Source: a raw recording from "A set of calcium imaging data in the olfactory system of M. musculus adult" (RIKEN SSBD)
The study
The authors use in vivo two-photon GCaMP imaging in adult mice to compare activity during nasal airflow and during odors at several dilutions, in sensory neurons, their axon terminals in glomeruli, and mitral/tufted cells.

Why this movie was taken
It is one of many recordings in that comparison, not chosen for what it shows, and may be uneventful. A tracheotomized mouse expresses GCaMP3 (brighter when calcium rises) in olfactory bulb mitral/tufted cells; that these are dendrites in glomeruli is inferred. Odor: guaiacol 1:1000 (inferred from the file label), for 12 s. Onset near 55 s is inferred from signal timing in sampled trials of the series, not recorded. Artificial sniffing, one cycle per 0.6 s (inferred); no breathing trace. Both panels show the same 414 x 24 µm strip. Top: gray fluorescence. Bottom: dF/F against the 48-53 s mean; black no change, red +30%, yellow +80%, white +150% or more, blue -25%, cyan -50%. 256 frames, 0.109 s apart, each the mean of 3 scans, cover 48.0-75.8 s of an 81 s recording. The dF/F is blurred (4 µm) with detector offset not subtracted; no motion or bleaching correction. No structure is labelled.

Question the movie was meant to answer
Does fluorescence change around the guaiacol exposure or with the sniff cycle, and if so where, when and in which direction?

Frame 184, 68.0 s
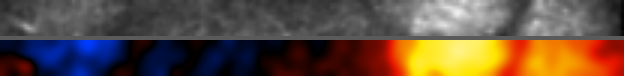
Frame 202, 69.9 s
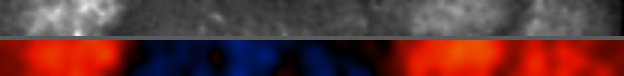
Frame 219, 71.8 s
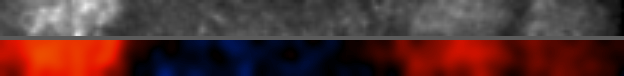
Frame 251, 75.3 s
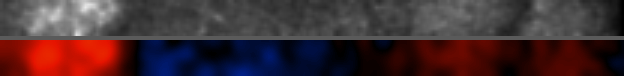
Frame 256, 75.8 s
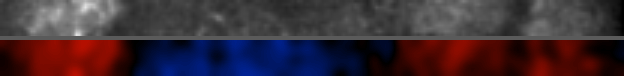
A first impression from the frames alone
Two regions on one beat emerge from the odor with opposite aftereffects on airflow pulses. Seen: before odor both pulse in step, by about 17% and 13%. After offset the end tuft's pulses return over about 2 s and settle at about 30%, without fading to the end. The middle stretch pulses at about half its earlier size around a mean about 6% below rest, a deficit that does not deepen. Inference: guaiacol changes the gain of airflow-driven activity in opposite directions in different glomeruli for at least 7 s. Candidates are presynaptic inhibition, lingering odor at low level exciting one receptor, rebound, or adapted mechanosensitive receptor neurons. This bears directly on the study's comparison, because an airflow baseline taken soon after odor would differ from one taken before it.

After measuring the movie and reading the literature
Odor leaves opposite aftereffects in neighboring olfactory glomeruli
In all four trials examined, all from one field of view, after a 12-second guaiacol odor one glomerulus-like patch of mouse olfactory bulb pulsed about 1.7 times as strongly with each artificial sniff as before, while a neighboring stretch pulsed at about 0.6 of its earlier strength; the cause is untested.

Several tests that the interpretation needs could not be run: a blank valve trial, a flow trace, other guaiacol doses, and sensory-axon imaging of the same glomeruli. What follows concerns two regions of one field, seen in 4 of 4 trials.

A mouse olfactory bulb is paced even before odor: each artificial sniff makes a bright end tuft and a broad middle stretch pulse together. Both respond early and strongly to guaiacol, then part company. After offset the tuft's pulses are 1.62-1.81 times their earlier size and the middle's 0.51-0.68 times. A model-free measure agrees, and comparing the two halves of the pre-odor period gives only 0.85-1.05. The ratios are uniform inside each region and switch at a sharp border. Lasting displacement is about 0.3 um and the tuft's structure is preserved. Frame averaging affects before and after equally. So the observation is confirmed.

Some details differ from the first reader's account. The tuft's mean first dips 6-14% below rest near 68 s, as a right-hand region gives an offset bump. The tuft then fades slightly and the middle's pulses creep up, in every trial, so both are slowly relaxing rather than fixed. The right-hand regions also pulse more than before, on decaying tails and out of step with their tiny earlier pulses.

Cause is untested. I infer adaptation of strongly driven sensory neurons or their synapses in the middle. Reduced mitral/tufted responses after 30 s of odor, of peripheral origin, are published in the nearest paper I opened (PMC4585128). Against this, the middle's mean does not recover with its pulses and the deficit is smaller in later trials. For the tuft, lingering guaiacol is at least as likely as true enhancement: it fades slowly, and its pulses come 4-13 degrees later relative to the middle than before odor.

I first read the return of pulse timing as support for an airflow origin. That does not stand: a 0.2% change in assumed sniff period shifts post-odor phase by about 25 degrees. 'Gain' is also unproven, since pulse and mean move together and GCaMP3 may be nonlinear, although tuft pulses stayed constant on a falling mean during odor.

The likely source paper (Iwata et al. 2017, Neuron) was not available, and the odor-afterimage paper could not be opened. In passages I read, none reported opposite changes of sniff-locked activity after odor. What remains new is modest: in this field, a baseline taken within 8 s of guaiacol differs from one taken before it, and in opposite directions for two neighboring regions.

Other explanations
1. Focus drift or motion. Against: about 0.3 um lasting shift, tuft structure kept, opposite signs at a sharp border, 4 of 4. For: middle correlation falls to 0.87-0.96, and the early dip coincides with shifts up to 1.35 px. Lasting effect under 4%.

2. Bleaching. Against: other regions rise, pulses are similar at each trial start, mean of the middle is flat. About 3% as main cause; it could add to the lowered mean.

3. Changed airflow after the odor valve. Against: one flow change would have to raise one region and lower another that pulsed in step. Cannot be tested without a flow trace or blank trial. About 7%.

4. Indicator nonlinearity. For: pulse and mean move together in both regions. Against: during odor tuft pulses stay near 51-53% while the mean falls from about 97 to 59%, so pulse size does not simply follow mean; this is not decisive because drive also changes. Likely contributor, 30%, so 'gain' is unproven.

5. Lateral inhibition of the middle. From the right-hand regions: they fall from about 75% to 20% while the middle's mean does not recover, but its pulses do rise slightly, so it is not excluded. From the tuft: not excluded. 20%.

6. Neuropil bleed-through. Against: sharp border, opposite sign. Under 3%.

7. Projection, averaging or excerpting. The data are single-plane strips; each frame averages 3 scans, about 5.5 frames per sniff. This reduces pulses by the same factor before and after, and cannot produce opposite ratios in one frame. Blur mixes only a few um. The excerpt stops at 75.8 of 81 s, so duration beyond that is unknown. The 48-53 s baseline cannot change the ratios.

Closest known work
Nearest opened: PMC4585128 (passages opened). Mitral/tufted GCaMP2 glomeruli respond less to odor for minutes after 30 s of odor, attributed to sensory neuron adaptation. Same: a post-odor reduction. Left as new: the test here is sniff-locked activity without commanded odor, within 8 s, and a neighboring region goes the other way.

PMC3761593 (Patterson, Lagier, Carleton 2013, odor afterimage): not openable, title only. It may already cover post-odor mitral/tufted activity, which limits any novelty claim.

PMC13116878 (passages opened): airflow-driven activity varies between glomeruli; imaged during and 10-14 min after long odor, not by sniff cycle.

PMC3027679 (passages opened): airflow-locked mitral/tufted firing in rat; no odor aftereffect in passages read.

PMC3578271 (passages opened): offset responses in juxtaglomerular neurons; different cells, transient.

PMC8369031 (passages opened): adaptation review; nothing on airflow pulses in passages read.

PMC6768483 (passages opened): effects of pressure change on glomerular signals, relevant to the flow rival.

PMC11908152 (opened, search words found nothing).

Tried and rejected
- Phase as evidence that post-odor pulses are airflow-driven: withdrawn. It depends on the assumed period; small standard errors in a check do not include that.
- Drift: rejected for the lasting effect.
- Absolute brightness across trials: saturated and black fractions are almost identical in every movie, suggesting per-movie contrast, so given little weight.
- Indicator nonlinearity alone: weakened by steady tuft pulses on a falling mean during odor, not eliminated.
- Pulse ratios of the right-hand regions: unstable, pre-odor pulses near noise.
- A fully unfading tuft and a fully static middle: not supported; both drift slightly toward rest.

